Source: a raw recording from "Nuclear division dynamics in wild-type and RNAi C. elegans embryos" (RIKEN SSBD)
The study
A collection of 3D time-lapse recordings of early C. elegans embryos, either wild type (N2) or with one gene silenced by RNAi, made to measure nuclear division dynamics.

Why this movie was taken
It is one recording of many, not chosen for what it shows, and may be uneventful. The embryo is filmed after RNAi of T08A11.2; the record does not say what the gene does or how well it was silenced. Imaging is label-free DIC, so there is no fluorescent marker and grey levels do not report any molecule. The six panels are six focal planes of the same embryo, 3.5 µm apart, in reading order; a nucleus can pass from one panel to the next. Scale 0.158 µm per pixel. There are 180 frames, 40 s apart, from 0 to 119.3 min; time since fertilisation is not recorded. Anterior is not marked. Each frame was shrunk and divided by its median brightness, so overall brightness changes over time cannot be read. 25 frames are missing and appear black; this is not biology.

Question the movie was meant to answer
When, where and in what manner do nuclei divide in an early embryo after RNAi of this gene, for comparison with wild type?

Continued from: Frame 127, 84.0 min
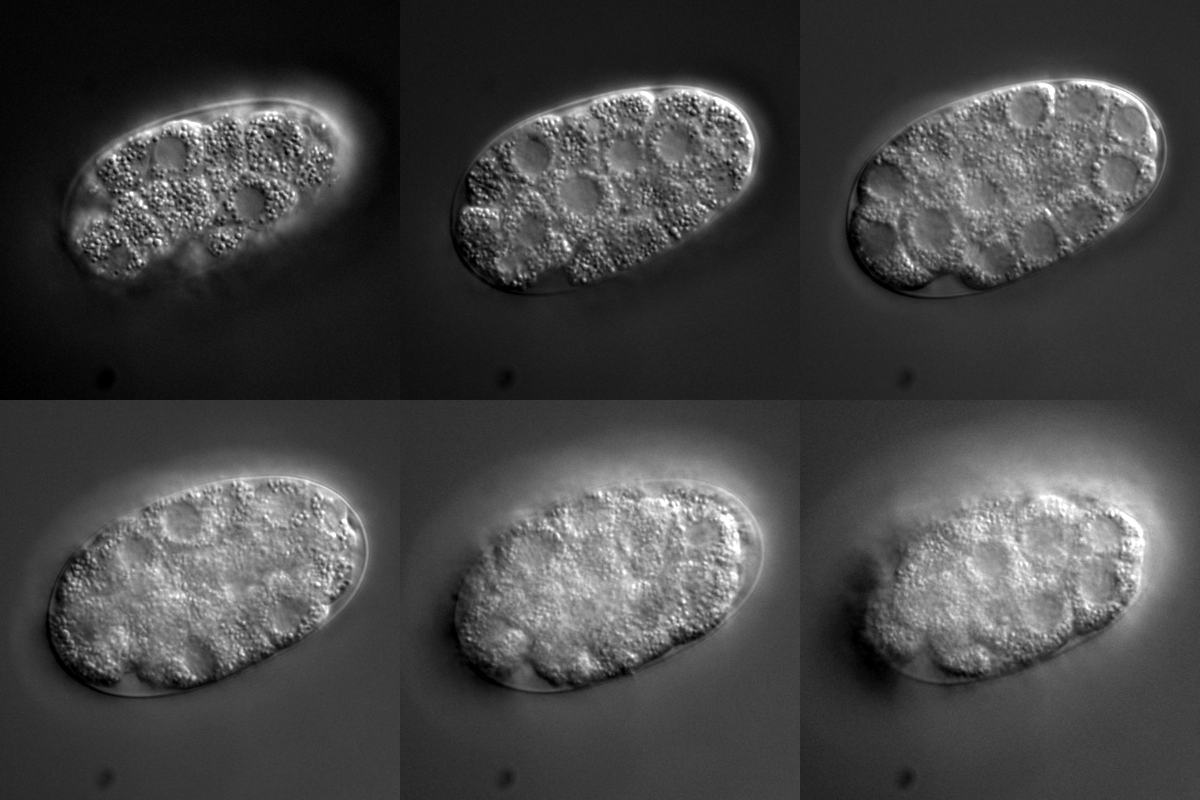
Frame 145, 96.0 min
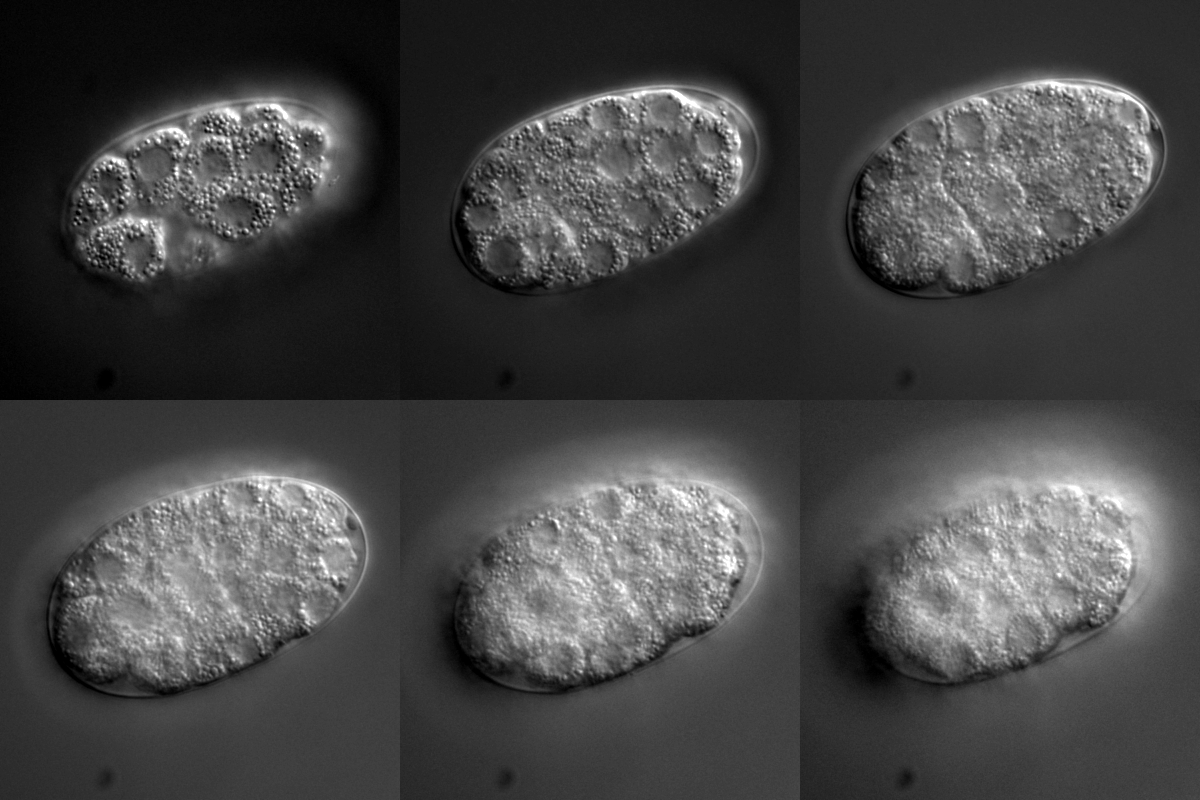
The AB lineage completes another division round, probably reaching about 32 AB cells, while the probable E daughters move inward. AB nuclei are still large at 86.0 min, fade by 88.0–90.0 min and return as many smaller nuclei by 92.0–96.0 min. Nuclear fading comes about 25 minutes after the previous AB round, which took about 16. Two wild-type embryos filmed the same way show 24–25 minutes for this step, so the longer cycle is normal rather than an RNAi effect.

The near E nucleus leaves the second plane by 90.0 min and is clearest in the fourth at 96.0 min, and its probable sister passes from the third plane to the fourth by 91.3 min. The anterior near-side MS-lineage nucleus stays in the nearest plane, so this is more likely ingression than another roll, strengthening the earlier suggestion. Apical myosin contraction probably drives it. Both E nuclei are still present at 96.0 min but smaller and less sharply smooth than at 94.0 min.

A small posterior cell, probably P3-derived, rounds toward the viewer by 90.0 min with a distinct nucleus. A ventral gap beside it persists at 96.0 min, so closure over E is not established.

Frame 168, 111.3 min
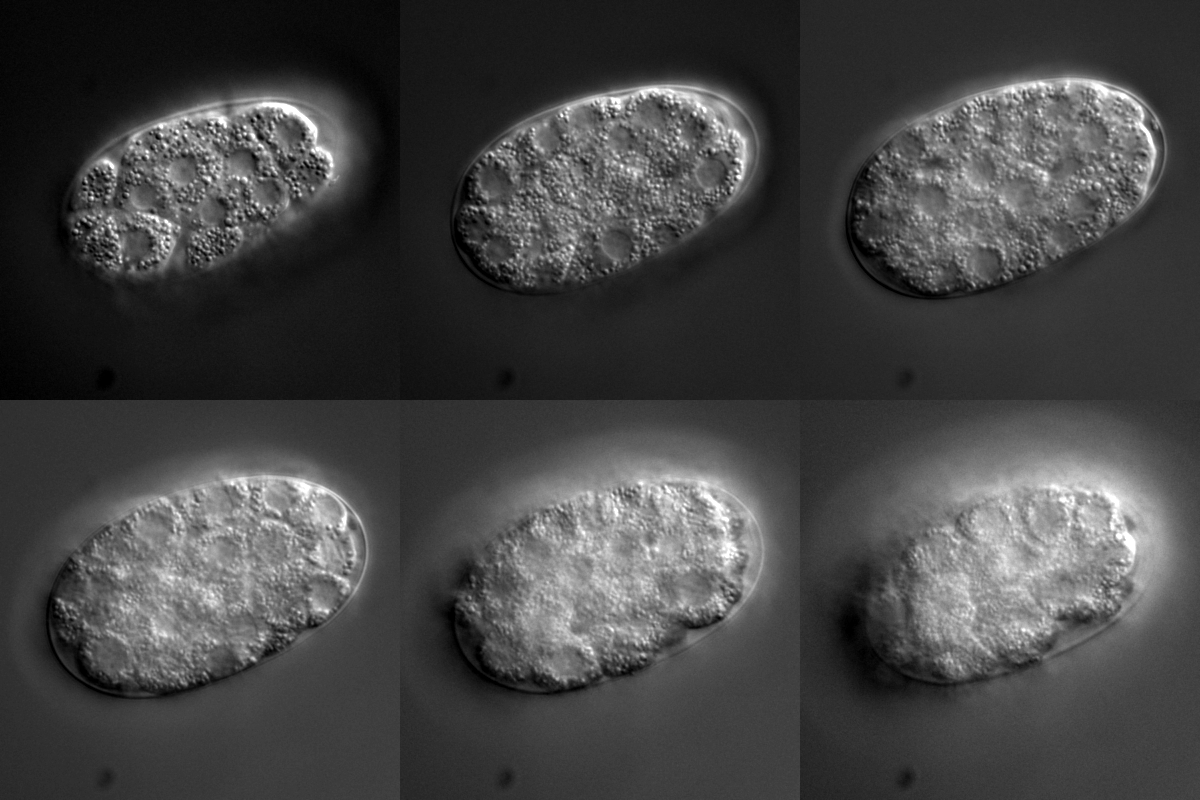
The AB lineage spends this interval in interphase, while the two inward-moving E daughters probably divide, cells on the ventral side close together and some MS-derived cells probably divide. Both E nuclei, still present at 96.0 min, are gone by 97.3 min, and smaller discs grow in the third and fourth planes nearby by 102.7 min. Sinking alone would have carried the nuclei into the fifth plane, where no matching disc appears, so they probably entered mitosis together, about 42 minutes after E divided. The MS daughters' cycle lasted only about 20, which fits the lengthened E cycle known from wild type.

AB nuclei, small after the last division, have become large, crisp discs in both the near and far planes by 111.3 min, as expected from continued nuclear import. No synchronous fading marks another AB round. The anterior near-side MS-lineage nucleus shrinks and fades between 98.6 and 101.3 min; by 106.0 min neighbouring small nuclei in its region suggest a completed division, although the plane of focus makes sisterhood uncertain.

A granular cell fills the near-side ventral gap by 98.6 min, and only a slit remains at 111.3 min. Neighbours spreading over the E cells could explain this, but the filler's identity is uncertain and a far-side notch persists. The small nucleated posterior cell, perhaps P4 or D, keeps its nucleus while another granular cell rises beside it; this need not be division. No RNAi defect is evident.

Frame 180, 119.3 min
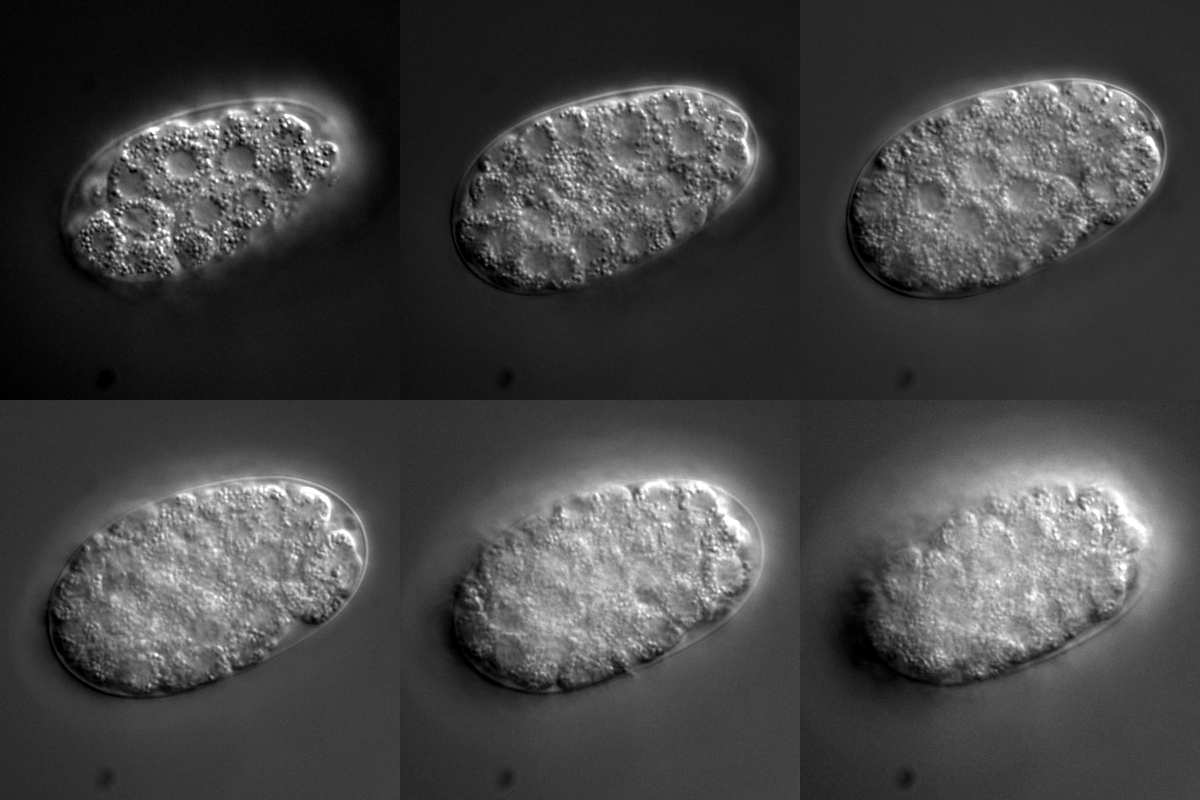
The AB lineage enters and largely completes another fairly synchronous division round, probably taking it from about 32 toward 64 cells. The large AB nuclei in the middle and far planes fade between 114.0 and 116.6 min, as envelopes probably break down. By 118.0 min the far dorsal surface is scalloped by smaller, rounded cells, probably new daughters, some with small clear patches. Fading comes about 26 minutes after the last AB round, so the cycle has not slowed much further.

Several nuclei in the nearest, ventral plane stay large and crisp throughout, so those cells follow a different clock and may be MS-derived. The small posterior cell also keeps its nucleus. A rounded granular cell narrows the slit beside it by 118.0 min, while a posterior-dorsal lobe recedes and leaves a fluid gap. Complete ventral closure over E remains unproven.

Divisions thus continue to the end with no evident RNAi defect, although weak silencing or maternal product could mask a requirement for this gene.

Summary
The early *C. elegans* embryo divides on lineage-specific clocks inside a rigid shell, so spindle position, cortical tension and cell contacts set its geometry. The pronuclei lay together at 0 min, their envelopes broke down by 2.7 min, and the zygote cleaved unequally by 7.3 min. AB divided at about 18–20 min and P1 at 20.7–22.7 min, giving the four-cell diamond at 26.7 min. ABa and ABp divided at about 31–34 min, EMS at 36–38.7 min and P2 at about 40 min. The embryo rolled inside its shell mostly at 39–42 min, slowed by 45 min and turned partly back as the AB cells entered mitosis. Further AB rounds came near 46, 63, 88 and 114 min. MS and E divided at about 54–56 min, C by about 60 min and P3 probably at about 64 min. MS daughters probably divided from 74 min and C daughters from about 82 min, while the probable E daughters kept their nuclei, moved inward from about 84 min and probably divided together at about 97 min. By 119.3 min many small cells packed the shell, but ventral closure was not established.

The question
The movie answers partly. Until the eight-cell stage, order and geometry are readable. P0 and P1 divided unequally near the long axis (6–7.3 and 20.7–22.7 min), and AB obliquely, ahead of P1 by about two minutes (18–20.7 min). ABa and ABp probably divided left–right (31.3–34.7 min), EMS anterior–posterior (36–38.7 min), then P2 unequally (40–40.7 min). All resemble wild type. MS and E then divided along the anterior–posterior axis, and P3 probably just after the next AB round. Later AB rounds have clear timing, matching two wild-type embryos and a second embryo of this RNAi to within about two minutes per cycle. Many sister pairs and spindle axes remain uncertain because nuclei overlap in depth and frames are missing. With so few embryos and unknown silencing, subtle effects cannot be excluded.

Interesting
1. The embryo rolled about its long axis fastest while P2 was dividing (39.3–40.7 min), slowed about eightfold by 44.7 min, and turned partly back as AB entered mitosis. Two wild-type embryos and the second RNAi embryo also roll at about this stage, so it is not an RNAi effect. Division-driven shape changes could power it; the roll is fairly certain, the cause a guess. Tracking labelled nuclei and myosin, with P2's division delayed or shell confinement reduced, would test it.

2. AB nuclear fading recurred after about 16, then 25 and 26 minutes. Wild-type embryos filmed the same way gave about 24 then 27 minutes, and 25 in another, for the last two steps; the second RNAi embryo gave 25 and 27. The slowing is therefore ordinary lineage timing, to a precision of one or two minutes. Histone-labelled embryos at one temperature would be needed to find smaller effects.

3. Divisions stayed apparently normal although the gene is annotated as the splicing factor *sftb-1*. Embryos depleted of its transcripts are reported inviable, yet homozygous deletion mutants from heterozygous mothers complete embryogenesis on maternal product (PMC6830814). Maternal protein or already spliced maternal mRNA could therefore carry early development here, or silencing could be weak; the movie cannot distinguish these. Measuring SFTB-1 protein and intron retention, and filming siblings to hatching, would. Confidence is moderate that gross early defects are absent, low about why.

